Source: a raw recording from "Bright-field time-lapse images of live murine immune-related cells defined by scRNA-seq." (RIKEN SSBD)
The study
The depositors filmed single live mouse cells, isolated each with an automated cell picker and profiled it by single-cell RNA sequencing, which gave its type. One set covers three cell lines (T cell, leukemia, hematopoietic progenitor); the other covers primary peripheral blood mononuclear cells (CD4+ T, CD8+ T and B cells).

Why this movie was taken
It is one of many recordings in a collection that pairs live images with a sequencing-defined cell type; it was not chosen for any event. It shows one primary blood CD4+ T cell. No treatment or control is recorded; medium, temperature and substrate are unknown. Greyscale bright field, one focal plane, Nikon Ti2-E inverted microscope, 20x objective; no fluorescent marker, so brightness is optical contrast and depends on focus. Single panel, 30 frames, 1 min apart, 0 to 29 min. The field is 32 x 32 µm, enlarged 4x from 100 x 100 px (0.08 µm per pixel as shown; original sampling 0.32 µm), with fixed contrast and no frames dropped or averaged. The crop appears to be re-centred on the cell (inferred), so travel across the dish cannot be read. Any other cell in view is of unknown type.

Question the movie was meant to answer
What do the outline, size and internal texture of a live CD4+ T cell look like in bright field over 29 min, and do they change?

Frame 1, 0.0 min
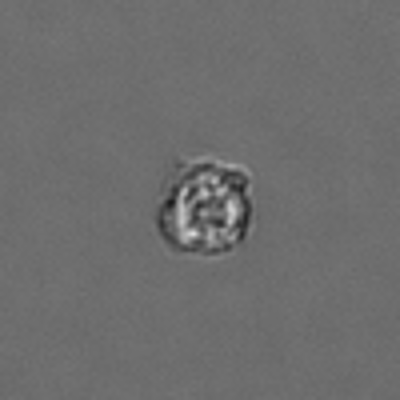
A CD4+ T cell from mouse blood is a small helper lymphocyte. In such cells a nucleus with dense, clumped chromatin fills most of the volume, leaving only a thin rim of cytoplasm for mitochondria and other organelles. Beneath the membrane, an actomyosin cortex sets the shape. When its tension is high and even, the cell stays round; local weakening or detachment lets blebs bulge out, and local actin polymerisation pushes out ruffles or a leading edge. T cells in blood are mostly quiescent, and they polarise and crawl when chemokines, adhesion ligands or antigen-presenting cells engage them. None of these is known to be present here, so the movie probes what the cell does on its own over 29 min.

At the start the cell is alone, about 7 µm across, which fits a small, unenlarged lymphocyte rather than an activated blast. It is rounded and has no obvious crawling front or uropod, but its cortex is not uniform: a low bulge widens one flank, and a small shoulder sits on the opposite upper side. These could be blebs or short ruffles, which a single frame cannot separate. The coarse mottling inside probably combines chromatin clumps and organelles around the nucleus, though refraction in one focal plane prevents assigning individual grains. The continuous border suggests an intact cell, without proving viability.

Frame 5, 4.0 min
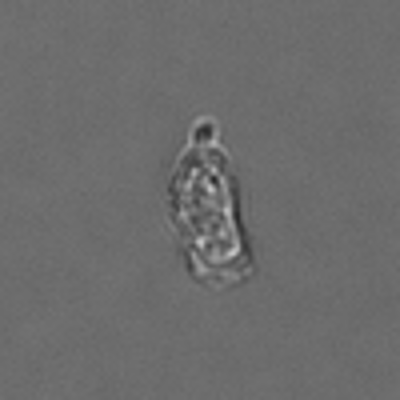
The T cell has broken its symmetry and is travelling as a polarised, amoeboid lymphocyte. It did not get there steadily: it pushed out opposite ends by 1 min, drew back to a compact body by 2 min, then elongated again with a ragged, ruffling end at 3 min and a shifted long axis at 4 min. It is now about 14 µm long and 5 µm wide. Against the faint fixed background behind it, it has moved about 44 µm in 4 min, fastest (15 µm/min) in the last minute, with the thin, grain-poor apron in front and the necked knob behind. The apron is therefore probably a lamellipodium, driven by Rac and Arp2/3 actin branching that excludes organelles. The trailing knob is probably a uropod, where RhoA and myosin II contract the rear, though a bleb remains possible.

Such quick, reversible change fits cortical remodelling, with membrane drawn from surface folds, rather than growth. The rounded start was therefore a passing state, and small size did not mean inactivity. Round CD4+ cells in this collection drift at only 3-6 µm/min on average, so drift may contribute but is unlikely to explain all of the travel. The trigger is unknown.

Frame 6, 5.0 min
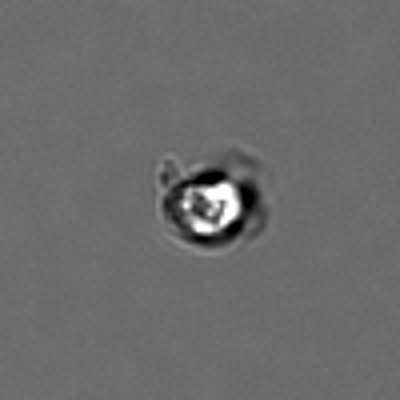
The T cell has pulled its elongated body back into a compact, probably thicker form within a minute. The main body is now about 7 by 6 µm, down from 14 µm long. Its strong lens-like contrast, a bright centre within a dark rim, fits a flattened cell that has rounded up off the surface. A focus shift could add to that contrast, but could not shorten the cell this much. If volume is conserved, the smaller footprint means a taller cell, not a shrunken one. The probable cause is myosin II contraction of the cortex together with weaker adhesion; an elongated cell tipping upright is also possible. Travel slowed from 15 to about 8 µm in this minute, as expected if grip or traction fell.

Polarity is not erased: a small knob remains on the trailing side, and faint, thin veils, probably lamellipodial remnants or new ruffles, fringe the leading side. If the knob is the earlier one, the axis has turned sharply, and the path has turned the same way. The grains seen earlier are now masked by refraction, so their loss says nothing about the organelles.

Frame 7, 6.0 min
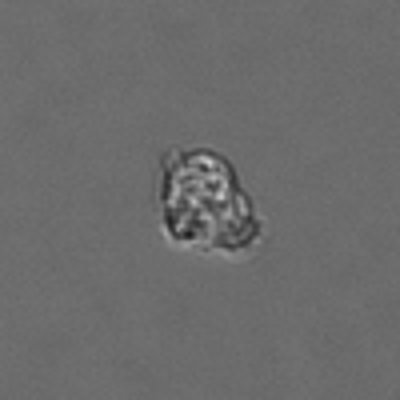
The T cell has relaxed from its tall, contracted form and is probably flattening again. Its outline now spans about 8 by 8 µm, and the strong lens-like contrast has given way to a thin border with grains visible throughout. A focus shift may contribute to that contrast change, but not to the new outline. Lower myosin II tension and renewed contact with the surface could together let the cell settle. It has not sprung back to its 14 µm length, so it is building a different shape rather than simply tipping down again.

The new shape is lopsided: a broad lobe with clear pockets bulges from the flank where the lower veil lay, probably a ruffle that filled with cytoplasm, though a bleb is possible. A small projection remains opposite, at the earlier knob's position; if it is the same structure, it has outlasted the contraction, hinting at a retained rear. The grains' return supports refraction having masked them.

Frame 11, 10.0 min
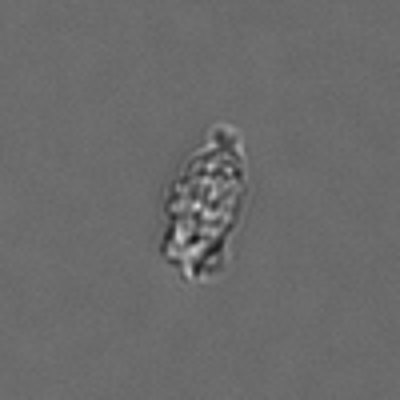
The T cell has gone through another round of contraction and re-extension, reaching nearly its earlier elongated form, about 13 by 5 µm. It withdrew the broad lobe and pulled into a compact, strongly refractile body by 7 min, then relaxed into a smooth oval at 8 min. By 9 min it had pushed out both ends and a side lobe at once; by 10 min the side lobe was gone and the body was stretched along one axis. This looks like competing protrusions, perhaps resolved because they share limited actin machinery and membrane, while cortical tension suppresses the loser.

Travel followed the same cycle: it fell to about 3.5 µm in the minute of contraction, within the range of passive drift, then rose to 9-14 µm/min as the cell re-extended. The nearly featureless oval weakens my suggestion that a rear knob persisted: the cell probably rebuilds its polarity. It rebuilt it facing much the same way, because the ragged, folded end leads and the small, grain-poor knob trails along the line of travel. Repeated recovery argues for active, reversible cortical remodelling rather than progressive damage; two rounds do not establish a regular rhythm.

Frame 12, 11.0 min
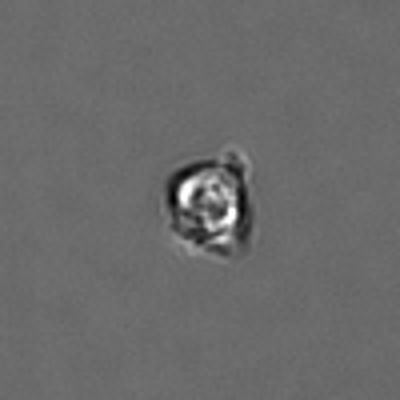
The T cell has contracted again, its third sharply refractile rounding after those at 5 and 7 min. Within a minute it shortened from about 13 µm to a body roughly 7 by 8 µm, and the dark rim and bright interior returned, so it has probably thickened as its footprint shrank. Myosin II tightening the cortex while adhesions let go remains the likeliest cause. It still advanced about 13 µm during that minute, so the body probably shortened by drawing its rear forward, or rounded only late in the interval. The uneven spacing of these contractions suggests episodic switching between spreading and contraction, not a steady rhythm.

The contraction did not erase all polarity. A grain-poor knob about 2 µm across stays at the same end as before and trails the cell, while the ragged leading end has collapsed into folds with a thin veil. The knob may be a uropod or a bleb that cortical tension keeps filled, and the veil leftover ruffle membrane. So the axis can outlast one contraction, even if the smooth oval at 8 min shows it can also be lost. The ring-like interior is probably refraction and cannot be read as the nucleus.

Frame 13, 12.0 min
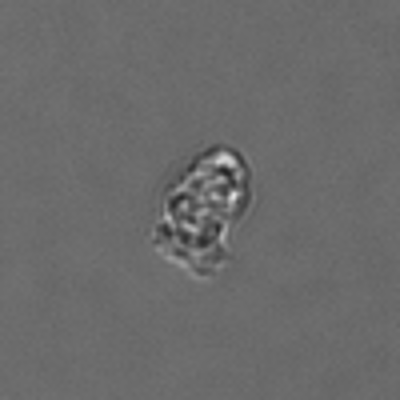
The T cell has come out of its third contraction within a minute and is spreading again, now about 10.5 by 6 µm. The heavy dark rim has thinned and grains show throughout the body, as after the earlier roundings, so cortical tension has probably eased and the cell flattened.

Its two ends are behaving differently. The folded end has spread into a thin, grain-poor apron with a scalloped edge, set off from the granular body by a slight waist. New Arp2/3-branched actin probably drives it, perhaps reusing membrane from the veil left at 11 min. The opposite end is a broad, smooth cap that has replaced or absorbed the small knob. That loss makes a stable uropod less likely and favours a bleb or short-lived protrusion, or a rear drawn back into the body.

The ruffling end led the cell before the contraction and has kept its place, so it remains the likely front. Yet the cell covered only about 3 µm in this minute, no more than round, unpolarised cells drift. Spreading an apron has therefore not yet restored locomotion, perhaps because the new front has little grip or traction.

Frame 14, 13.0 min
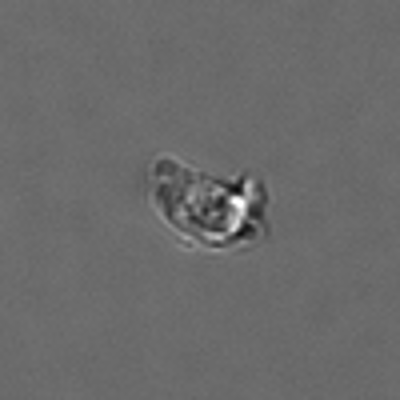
The T cell has turned its long axis through most of a right angle within a minute while staying about 10 µm long. It skipped the full rounding seen earlier, at least in the sampled frames, so it can probably reorient without first contracting completely.

Its two ends now differ sharply. One has spread into a broad, low-contrast lobe with a smooth edge, probably flat cytoplasm behind a new actin-driven protrusion. The other is pinched and strongly refractile, with small folded lobes beyond a bright crescent. Local myosin II contraction could gather the membrane there, but collapsed ruffles or blebs on a lifted edge would look similar. Neither end is leading: the cell moved only about 6 µm in this minute, and across its new long axis rather than along it. That little travel could be drift, so the differences between the ends do not amount to a working front and rear.

The scalloped apron is gone from its former place, which weakens my suggestion that it marked a lasting front. Either it withdrew while a new protrusion formed elsewhere, or the body swung round and the apron became the folded end; one-minute sampling cannot separate these.

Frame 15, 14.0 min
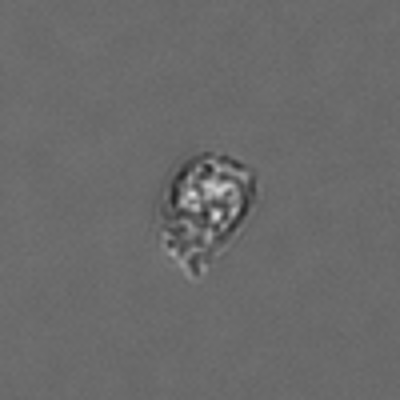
The T cell has partly contracted and reorganised its polarity again, gathering most of its contents into a rounded body about 7 µm across while one end stays extended, for a total length of about 10.5 µm. A dark rim and bright interior have returned around the body but not across the protruding end, so the body has probably thickened while that end stays thin. This suggests that cortical tension and adhesion differ between regions, rather than the whole cell rounding up at once.

The extended end is a ragged, low-contrast skirt with small lobes. It could be actin-driven ruffles pushing out or a rear still being pulled in, and one frame cannot give its direction. Both the broad smooth lobe and the pinched, bright end of 13 min are gone, and the long axis has swung sharply. The pinched end was therefore probably a brief local contraction or fold rather than a stable uropod, though whole-cell rotation remains possible.

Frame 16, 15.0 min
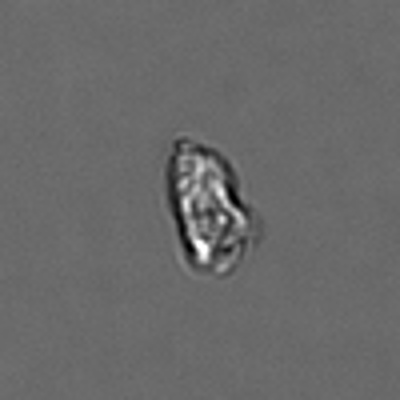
The T cell has regained directional travel as a narrower, smooth-sided body about 11 by 5-6 µm, having drawn in its ragged skirt or filled it with cytoplasm. After three slow minutes (3-6 µm/min) it covered about 13 µm in this one, straight along its new long axis. Strong refraction now runs along both flanks instead of outlining only a rounded body, so the cell is probably thick and almost cylindrical along its length. A cortex squeezing the sides could produce this shape and push contents forward without changing volume; a focus shift may add contrast but cannot explain the new outline.

My earlier pairing of strong refraction with rounding was too simple, because this cell can be refractile, elongated and moving at once. The tapered end, which trails, bears a tiny knob, perhaps a bleb, a membrane tuft or the start of a uropod. The broader end leads, with a curved fold and a very faint veil on its flank, perhaps leftover skirt membrane or a new ruffle. In other work, adherent naive CD4+ T cells crawled at about 14 µm/min and swam at about 6 µm/min when adhesion lapsed (PMC10562802). A similar change in grip could lie behind this recovery, but contact with the surface is not visible.

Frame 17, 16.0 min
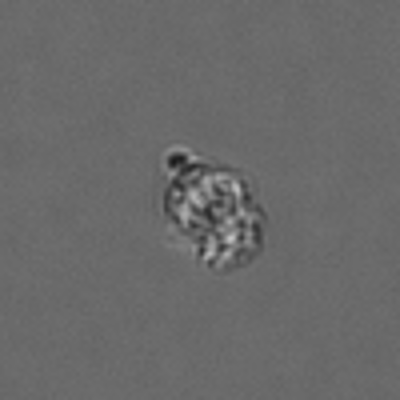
The T cell has relaxed out of its thick, cylindrical form and is probably flattening while it keeps moving, by about 13 µm in this minute. Its body has widened from about 5 to 7 µm and shortened to about 9.5 µm, while the heavy refraction along its flanks has given way to a thin border with grains throughout. Cortical squeezing of the sides has probably eased, letting the contents spread sideways.

Cytoplasm has moved into a broad, granular lobe at the wider, leading end, set off by a shallow waist. The lobe reaches about where the faint flank veil lay, which favours that veil having been a new ruffle that then filled. Another faint veil now fringes the opposite flank.

The tapered end keeps its knob, now a distinct bead about 1.5 µm across. Its reversed contrast, dark within a bright halo, suggests that it sits at a different height from the body. It lies almost directly behind the cell, which favours a small uropod lifted off the surface over a bleb or membrane tuft. A trailing knob opposite a spreading lobe fits a rear and a front, but earlier such pairings did not last.

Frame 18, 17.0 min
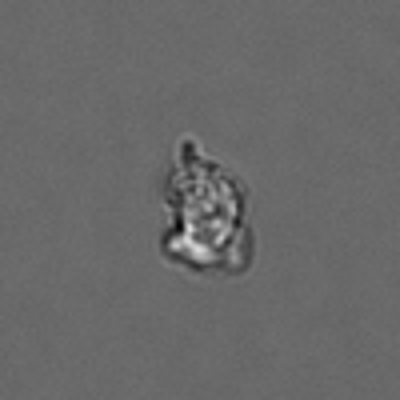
The T cell is moving at about 11 µm/min with clearly different ends, now about 10.5 µm long. The knob has stayed at the trailing end since 15 min and has drawn out from a bead into a dark, blunt prong about 2 µm long. The prong has come along with the cell over more than 20 µm since it was a tiny knob, so it is not a tail anchored at one spot on the surface. Drawing out while trailing suits a small uropod better than a round bleb, though a membrane tuft or a dragged tail remains possible.

At the leading end, the granular lobe has given way to a smooth, grain-poor collar with a lobe at each corner, while the grains lie within an oval body. The organelles have probably been drawn back, or new cytoplasm has pushed out ahead of them, as branched actin would do. The brighter corner is strongly refractile and probably thick or folded; the other is fainter and probably thinner.

This is the most persistent pairing of front and rear in recent minutes, and the direction of travel supports it.

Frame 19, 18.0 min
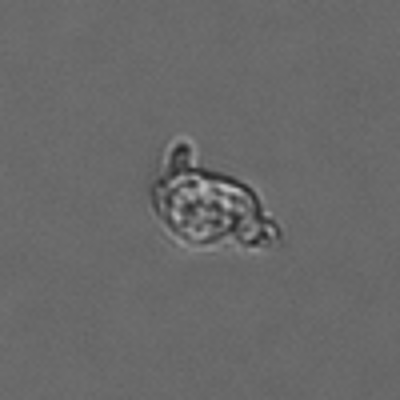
The T cell has dismantled its broad collar and swung its body through roughly 60 degrees, yet its prong still points backward. The body is now a smooth, granular oval about 5.5 µm wide, and the cell is nearly 11 µm long. Actin turnover and local contraction have probably withdrawn the collar, leaving a pinched cluster of small, rounded lobes at one end. That cluster lies toward the leading side, so collapsed or re-forming ruffles, or blebs, are likelier than a rear structure.

The prong has thickened slightly and gained a paler core, consistent with cytoplasm filling a finger-like extension. It now rises from the flank of the swung body, but trails within about 20 degrees of the line of travel. The cell moved about 13 µm in this minute and carried the prong with it, so the body did not pivot around a prong fixed to the surface. The rear is therefore better defined by travel than by the body's long axis, which fits a uropod-like structure that is kept while the rest of the cell is reshaped.

A thin, grain-poor margin near the prong may be a new protrusion, but it lies off the line of advance.

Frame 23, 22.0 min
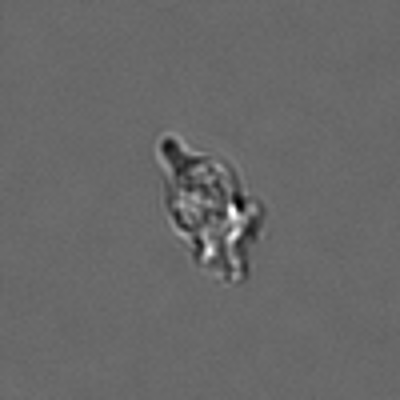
The T cell has kept its prong at the rear while repeatedly rebuilding its front, travelling at 12-17 µm/min. The prong, first seen as a knob at 15 min, shortened to a bead at 19 min, drew out in line with the body at 20 min, shortened at 21 min, and lengthened again to about 2.5 µm by 22 min. Through most of these changes it pointed almost directly away from the direction of travel, and it was carried some 60 µm in the last 4 min. A uropod therefore suits it better than a bleb or a tether fixed at one spot; its molecular makeup is unknown.

The leading end changed faster: a tapered tip gave way to thin, spread veils, then a necked, granular lobe, and now strongly refractile folds with finger-like lobes. Actin-driven ruffles are probably extending, folding and collapsing there. The cell, now about 13 µm long, avoided full rounding in these frames and also avoided the slow minutes that followed earlier roundings. Its speed, elongated shape and rear prong together suggest self-propelled movement, with some passive drift possibly added, but whether it grips the surface or swims just above it is not shown.

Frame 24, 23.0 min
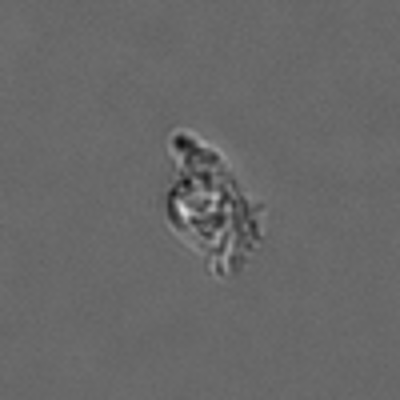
The T cell has pushed granular cytoplasm into the base of its prong while its folded opposite end flattens. The free prong has shortened from about 2.5 µm to a dark bead of roughly 1.5 µm. The bead now caps a granular lobe, which a notch on one flank sets off from the main body. Contraction of the body cortex could squeeze contents that way, or the prong's base may simply have widened as tension eased. In crawling T cells, organelles often gather near the uropod, so this fits a rear, but the grains cannot be identified.

At the far end, the bright, thick folds have become a low-contrast, streaked skirt along the flank, with a fine spike about 1 µm long. The ruffles have probably spread thin again; the spike could be a filopodium or a retraction fibre. The cell is still about 12 µm long, so it has redistributed its contents without rounding up. A new bright crescent on the other flank suggests local thickening there.

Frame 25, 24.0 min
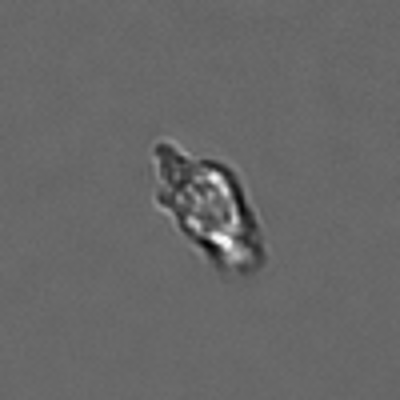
The T cell has gathered its spread skirt into a thick, smooth-sided body while staying about 13 µm long and moving about 15 µm in this minute. Strong refraction now lines both flanks, much as at 15 min, so the cortex has probably tightened around the sides. The streaked skirt and fine spike are gone, replaced by a blunt, bright, blurred end, which leads. Because the opposite end is still sharp, this blur is local and probably means that the front has lifted out of the focal plane, perhaps as adhesion there was lost.

The trailing, prong-bearing end has instead filled and broadened. Its dark bead has merged into a granular, tapering lobe, and a smaller lobe has appeared beside it across a notch. Contents squeezed from the tightening body could do this, or actin could be pushing out small protrusions at the back. The cell has not reversed: it is still advancing away from the prong, along its long axis. The broadening is therefore more likely a widened rear than a new front.

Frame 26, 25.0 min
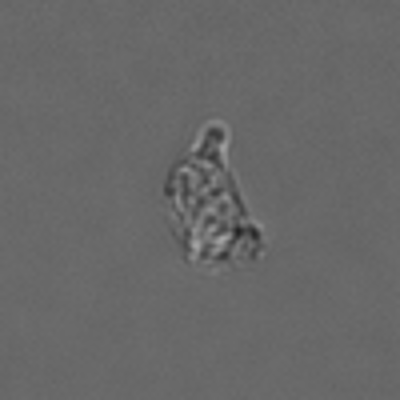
The T cell has relaxed its tightened sides and is probably flattening again while travelling at about 16 µm/min. The heavy refraction along both flanks has gone, grains show throughout the body, and the outline tapers from a base about 7 µm wide over a length of about 12 µm. The leading end, blurred at 24 min, is now in focus and spread into a ragged, low-contrast fan with a folded lobe at one corner. It has probably settled back onto the surface, with branched actin extending new ruffles there.

At the rear, the broad lobes have given way to a single necked prong about 2.5 µm long with a dark, rounded tip. This again favours a small uropod opposite a ruffling front. The prong's direction has swung, but the cell's path has turned the same way by about 20 degrees, as a trailing structure would. Continuity is less certain, because a dark bump on the flank could be either the former smaller lobe or the old prong's remnant.

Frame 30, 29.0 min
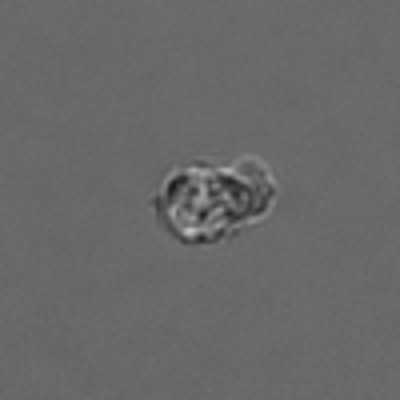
The T cell kept travelling through another tightening and relaxation, then lost its most durable polarity in the last minute. At 26 min its flanks thickened while the prong trailed directly behind a narrowed front. By 27 min, after a slower minute (10 µm), the prong had shortened to a knob and the leading end splayed beyond a neck. At 28 min the cell re-extended to about 12 µm with a blunt, tapered tail still behind; its leading end was squared and intensely refractile, probably contracted and lifted off the surface.

That end then flattened or was drawn in, leaving a granular body about 9.5 µm long lying mostly across its recent path. A smooth, pale lobe about 3 µm across now bulges from the flank, a bleb or a young protrusion not yet filled with organelles. No prong is recognisable; it may have become this lobe or the tiny nub at the other end. The tail-like rear was therefore long-lived but not fixed.

Over 29 min, outline and apparent texture changed repeatedly, without division, obvious sustained growth or lysis, while the cell moved about 320 µm. Part of that could be passive drift, but the speed, the trailing prong and the link between elongation and speed point to an actively migrating cell.

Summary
A T cell's shape reflects a balance between actin-driven protrusion, myosin II tension in the cortex and adhesion to the surface. None of these was labelled, so their roles here are inferred. This small CD4+ T cell began rounded, about 7 µm across, and had stretched to about 14 µm by 4 min. It then alternated between compact, strongly refractile forms at 5, 7 and 11 min and flatter or elongated forms at 4, 6, 10 and 12 min. Cortical contraction with loss of adhesion, followed by relaxation and respreading, probably explains these switches. Against the fixed background the cell also travelled, at about 10 µm/min up to 11 min, 5 µm/min from 11 to 14 min while it reoriented, and 14 µm/min afterwards. From 15 min it tightened regionally without fully rounding up. A knob at 15 min became a prong that trailed the cell, probably as a uropod, and left a blunt tail still visible at 28 min, though its continuity was less certain after 24 min. The leading end repeatedly ruffled, folded and spread. By 29 min the prong was unrecognisable, and the cell was about 9.5 µm long with a smooth, pale lobe.

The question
The movie answers partly. It clearly shows that this cell's outline changes within minutes: rounded at 0 min, elongated at 10 min, smooth-sided at 15 min, pronged at 22 min and lobed at 29 min. Projected length ranges from about 7 to 14 µm, but no sustained growth is evident. Volume cannot be measured from one focal plane. Apparent texture also changes, from dispersed grains at 10 min to strong flank refraction at 15 min. Cell thickness and focus affect this contrast, so it does not establish that organelles or chromatin changed. Re-centring hides travel only at first sight: displacement against the background adds up to about 320 µm in 29 min. Round cells in the collection also drift, at about 3-7 µm/min on average and generally the same way, so the cell's own speed and the straightness of its path are uncertain. One cell cannot define CD4+ T cells: three others in this collection stayed nearly round throughout.

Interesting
1. The prong pointed almost directly away from the direction of travel in most frames and was carried along for well over 100 µm. It therefore marks the rear and is not a tether fixed to one spot. Confidence is high that it trails and moderate that it is a uropod. Labelled CD44 or phosphorylated ERM proteins, with surface-contact imaging, would test its identity.

2. The cell moved faster when elongated, and its slowest minutes came during or just after whole-cell rounding. In other work, naive CD4+ T cells on ICAM-1 with CCL21 switched between adherent crawling at about 14 µm/min and swimming at about 6 µm/min (PMC10562802). Intermittent adhesion could explain both the rounding and the slow phases here. Confidence is low, because contact was not imaged and drift contributes. Interference reflection imaging with drift measured on beads would test it; myosin inhibition would test the cause of the rounding.

3. The cell was very active although small and without an obvious partner. It may be naturally motile, or responding to isolation, the surface or unseen soluble cues such as chemokine. Transient T-cell receptor stimulation is a less obvious cause, since in other work it left T cells with several lamellipodia and no uropod (PMC2928276). Activity is certain, its cause unknown. Its paired transcriptome could be checked for activation and migration genes and compared with those of the round CD4+ cells; varying the substrate and chemokine would test outside cues.

